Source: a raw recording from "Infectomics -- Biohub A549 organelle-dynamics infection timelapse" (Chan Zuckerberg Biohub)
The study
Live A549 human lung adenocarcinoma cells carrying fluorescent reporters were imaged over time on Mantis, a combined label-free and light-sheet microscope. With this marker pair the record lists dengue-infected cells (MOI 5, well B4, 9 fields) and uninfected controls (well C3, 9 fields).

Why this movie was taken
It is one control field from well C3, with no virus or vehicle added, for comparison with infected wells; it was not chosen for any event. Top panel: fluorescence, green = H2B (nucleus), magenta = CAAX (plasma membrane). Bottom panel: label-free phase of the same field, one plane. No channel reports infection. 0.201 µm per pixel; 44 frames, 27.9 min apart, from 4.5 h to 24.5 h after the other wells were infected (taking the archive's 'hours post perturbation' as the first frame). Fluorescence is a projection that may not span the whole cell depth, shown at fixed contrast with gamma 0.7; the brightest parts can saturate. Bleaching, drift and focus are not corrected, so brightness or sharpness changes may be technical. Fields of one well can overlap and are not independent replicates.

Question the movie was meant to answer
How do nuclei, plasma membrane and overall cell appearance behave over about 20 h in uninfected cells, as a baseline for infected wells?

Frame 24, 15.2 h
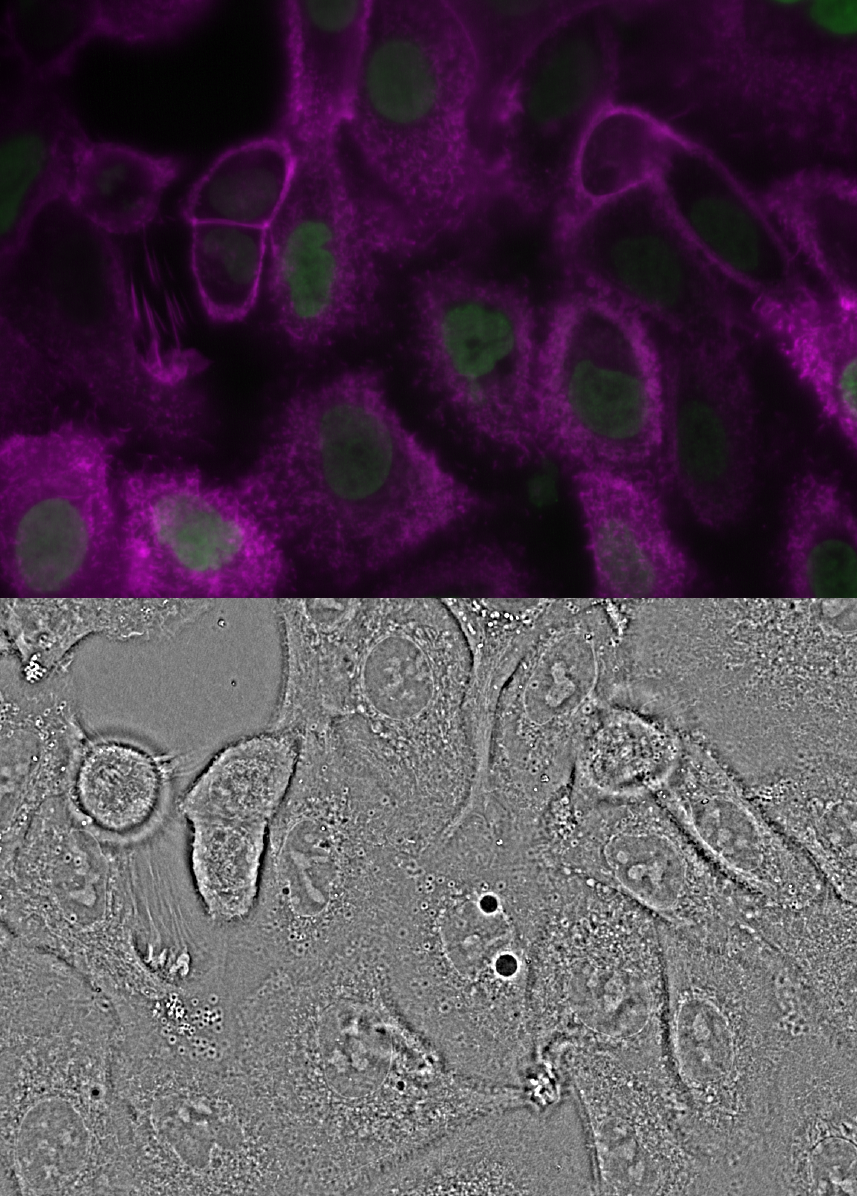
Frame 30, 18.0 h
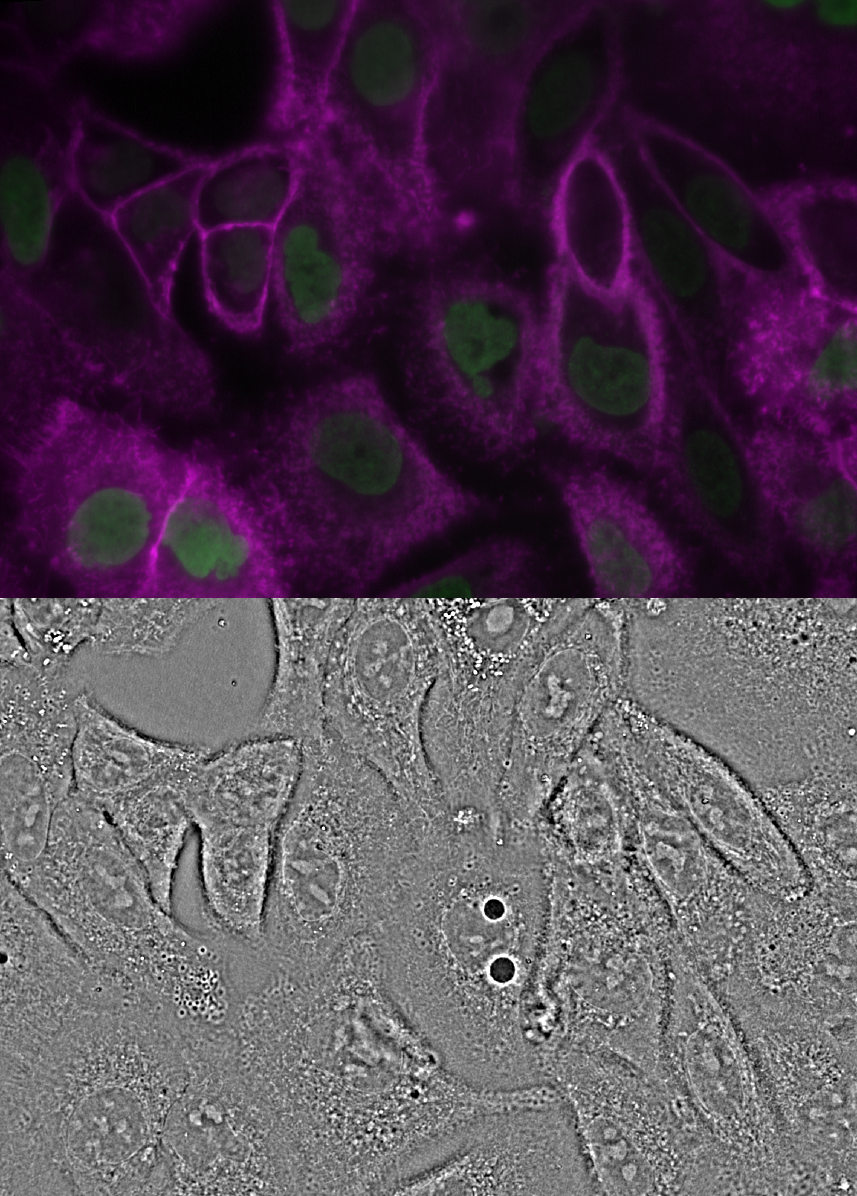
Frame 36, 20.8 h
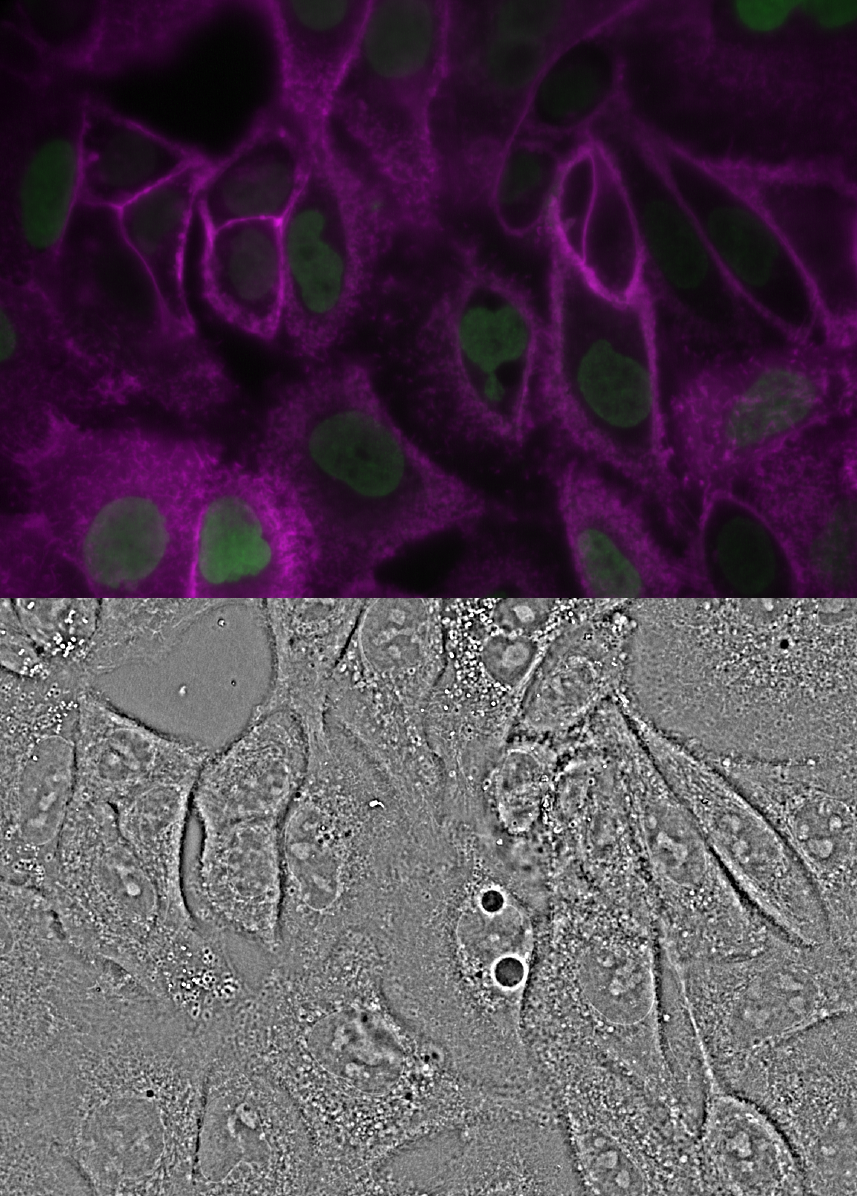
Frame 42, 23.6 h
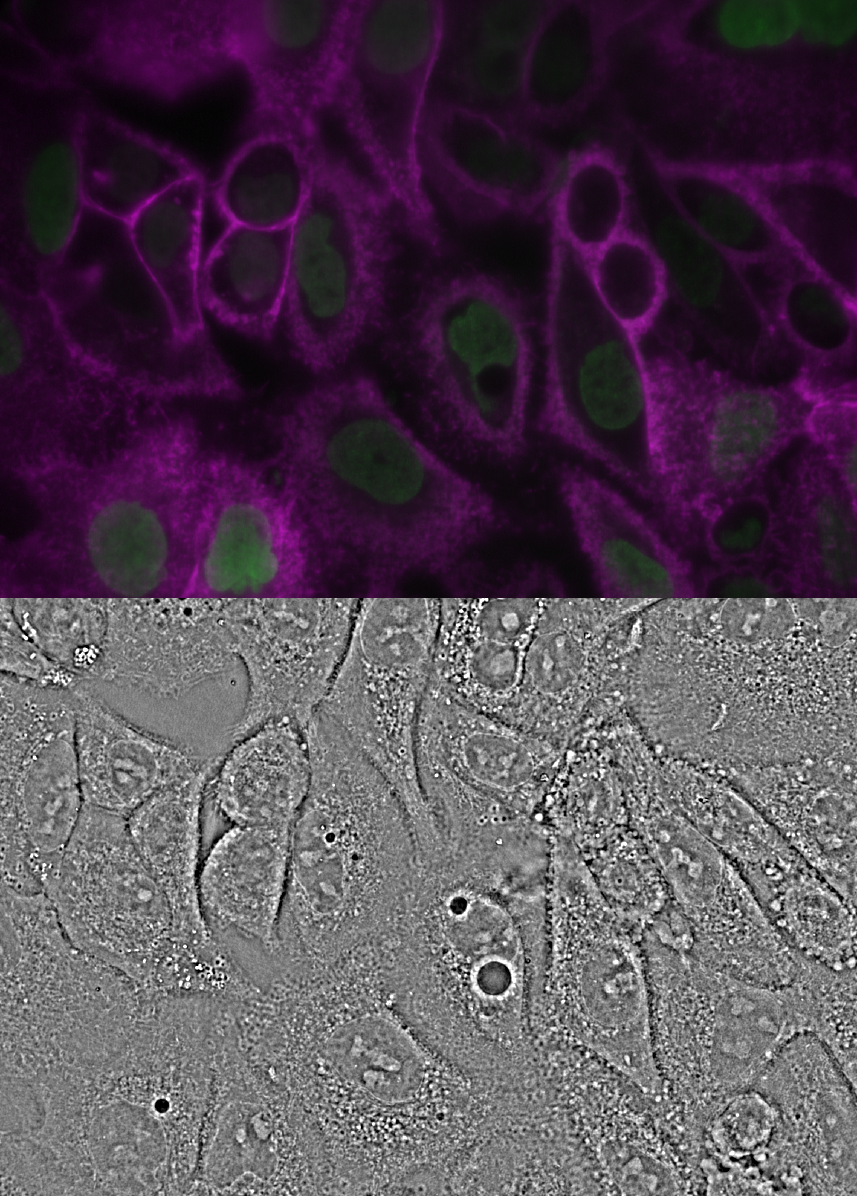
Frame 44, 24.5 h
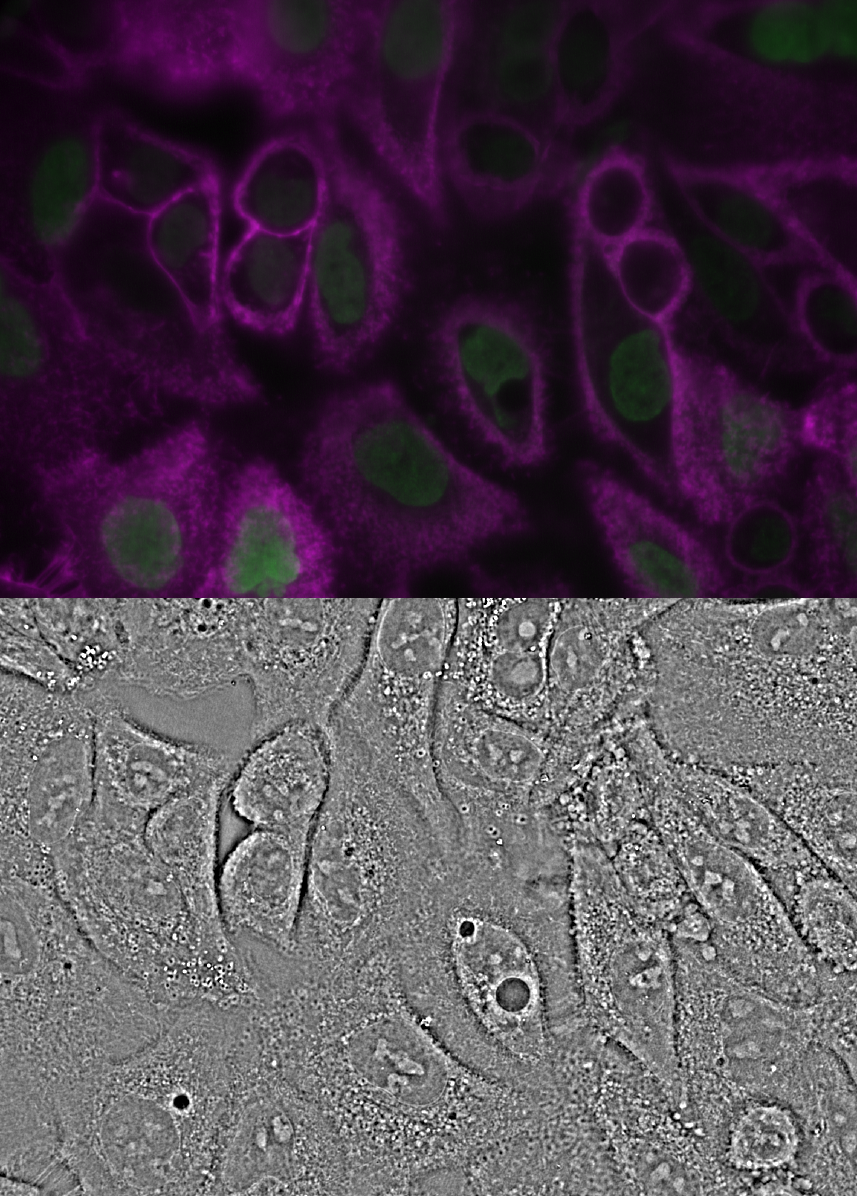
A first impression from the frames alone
Possible cell-in-cell intrusion: an H2B-poor body docks on its neighbour, folds, and ends as two round compartments apparently held within the neighbour's outline. Seen: a CAAX-rimmed oval with little H2B compacts and moves down (15.2-17.5 h) onto the pole of the CAAX-rich cell. From 18.5 h the right rim of the oval looks continuous with the lower cell's margin. A lengthwise crease with crumpled membrane is present by 19.8 h, a round inner compartment with a blebby tuft beside it at 21.2 h, and two smooth end-to-end compartments from 22.2 to 24.5 h. The lower cell tapers around them. The crease forms while the cell just above rounds and divides. Known: entosis makes round internalised cells and can be linked to mitotic rounding. Inference: partial cell-in-cell invasion, an unseen division of a reporter-poor cell, nuclei rimmed by CAAX, or simple overlap. A projection and one phase plane cannot separate these.

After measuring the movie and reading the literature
Two dim cells squeezed against a neighbour
In one event in an uninfected control movie, a cell with almost no nuclear label crept up against a brighter cell and, over about two hours, came to appear as two round compartments; the images show no sign that these were swallowed and fit two cells packed beside the neighbour, but depth was not recorded in this movie.

The tests that would settle this, z-sections through the cells and a DNA label for the H2B-poor ones, could not be run. This is one event in one of five movies looked at.

What is seen: an H2B-poor cell moves in from the right, contracts and comes to rest on the tip of a CAAX-rich neighbour. At frame 32 a membrane septum appears beside its left rim. The septum shifts right by 9, 9 and 6 px per frame and then stalls, while the outline widens. The old compartment shrinks from 276 to 180 µm² as a new one grows from 49 to 169 µm². By 21.6 h there are two round compartments end to end. The first reader saw this sequence correctly.

The claim of enclosure is not supported. At frames 30-37 the oval's lower tip does sit in a cup formed by the neighbour's margins. By frames 40-44 the neighbour's right margin begins at the lower compartment's tip, and both compartments project past it. On that free side a second membrane is found in only 2 of 168 rays for the lower compartment and 18 of 168 for the upper. The same test finds known double membranes in 32 of 32 rays, and gives 37 of 84 in an ordinary sister pair. It cannot resolve a thin, closely apposed host sheet. The neighbour's nucleus keeps no crescent shape, though frames 32-40 could not be measured.

How one outline became two is open. A second cell widening into the imaged slab explains the off-centre start and the growing width, and I put it at about 50%. An unseen division is next, at about 28%: the products are near-equal and both H2B-dark, and total area is nearly constant afterwards, which counts for it. Against it, 7 of 7 mitoses inspected in three fields rounded visibly, but the phase score does not separate every mitosis. Invasion is about 14%. The origin of the second cell is never seen, and phase shows only one evident nucleus at frames 26-29, which counts against a second cell already in place.

The projection could itself create the picture: cells at different heights overlay to look like a pocket, and a cell entering the slab looks like a new compartment. The rim and area results cannot remove this.

The nearest paper opened found no evident engulfment in A549 and used z-stacks to exclude overlap. Mitotic entosis in other adherent lines is known, as are its vacuole and crescent nucleus. The dataset has no paper. Nothing new is established; the archive's raw 3D data could decide.

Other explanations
1. Unseen division of the oval at about 18.9-19.8 h (about 28%).
 For: near-equal H2B-poor products; roughly constant total after frame 33; no clear nucleus in phase at frames 32-36; one mitosis in 001001 splits a cell of 253-278 µm² into compartments of 178-184 and 125-142.
 Against: 7 of 7 mitoses inspected round visibly (3 in the main movie, 2 in 001001, 2 in 000000) and no rounding is seen here; the septum is lengthwise, off-centre and slow. Limits: a visible metaphase scored only 1.24 on the phase measure, inside the oval's range, and a brief or tilted division between frames 27.9 min apart could be missed.
 A variant, mitosis during the rounding at frames 23-25 with one sister stacked out of plane, merges with the best explanation.

2. Partial cell-in-cell invasion or entosis (about 14%).
 For: cupped lower tip and flanking margins at frames 30-37; second peaks on the left side in 38 and 40 of 168 rays, where the lower cell or other membranes flank the compartments. The ordinary sister pair gives 27 of 84 on its left side, so this is not specific.
 Against: almost no second rim on the lower compartment's free side (2 of 168), no lasting crescent nucleus, no vacuole gap, compartments outside the outline at the end. The dividing neighbour's H2B-positive daughters stay outside. One paper reports engulfment not evident in A549.

3. CAAX-rimmed nuclei of one flat cell (about 4%).
 Against: the oval is tracked as a whole migrating cell with retraction fibres and a nucleus inside the rim in phase.

4. Vacuole or fluid space as the new compartment (about 4%).
 Against: granules and a nucleus-like body in phase, uncertain.

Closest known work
- PMC6076230 (passages opened; nearest): entotic engulfment in cancer lines including lung lines; z-stacks used to show enclosure rather than cells growing on top of each other; internalised cells could divide. Same: lung cancer cells, the same overlap problem. Differs: its text says engulfment was not evident in A549 (its supplementary figure was not seen), and it has the enclosure evidence that is missing here.
- PMC5505699 (passages opened): mitosis-driven entosis in adherent cells, constitutive in MCF7 and HCT116; one or both daughters can enter a host. Differs: no A549 passage was returned, and no mitosis of the oval is seen here.
- PMC5624876 (passages opened): entosis stages in A431 and MCF7 with one to four inner cells, a vacuole and a crescent host nucleus. Differs: those hallmarks are not seen here.
- PMC12524069, PMC10907354 (search openings only).
What is left as new: nothing established. A proven pocket in A549 would be a possible new case.

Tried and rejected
- Phase edge contrast as a mitosis test: one visible metaphase scored 1.24, within the oval's range, so it is weak; absence of rounding rests on inspection.
- Direction-averaged rim profiles: averaging could hide a second membrane, and the lower compartment at frame 42 has a shoulder on its right-side rim about 2 µm out. Replaced by per-ray counts.
- Left outer rim: split peaks in some septum profiles (551/560, 549/554, 554/559 px in frames 33, 34, 36). They coincide with crumpled membrane or debris; a double membrane there is not excluded.
- Green/CAAX ratio to assign rims to a cell: not usable, because the green channel follows CAAX and the ranges overlap. Green in the lower cell's cytosol is higher than in the right neighbour (12.7-18.0 against 7.3-9.3) but was not used to trace membranes.
- Host nucleus shape at frames 32-40: threshold leakage.
- Some control daughter areas (main left pair frames 22, 26, 40; 001001 frame 39): watershed leakage.
- Splice or drift: frames evolve continuously and neighbouring nuclei keep position.
- A finger-like membrane with raised green signal in the left lobe at frames 34-37 is unexplained.

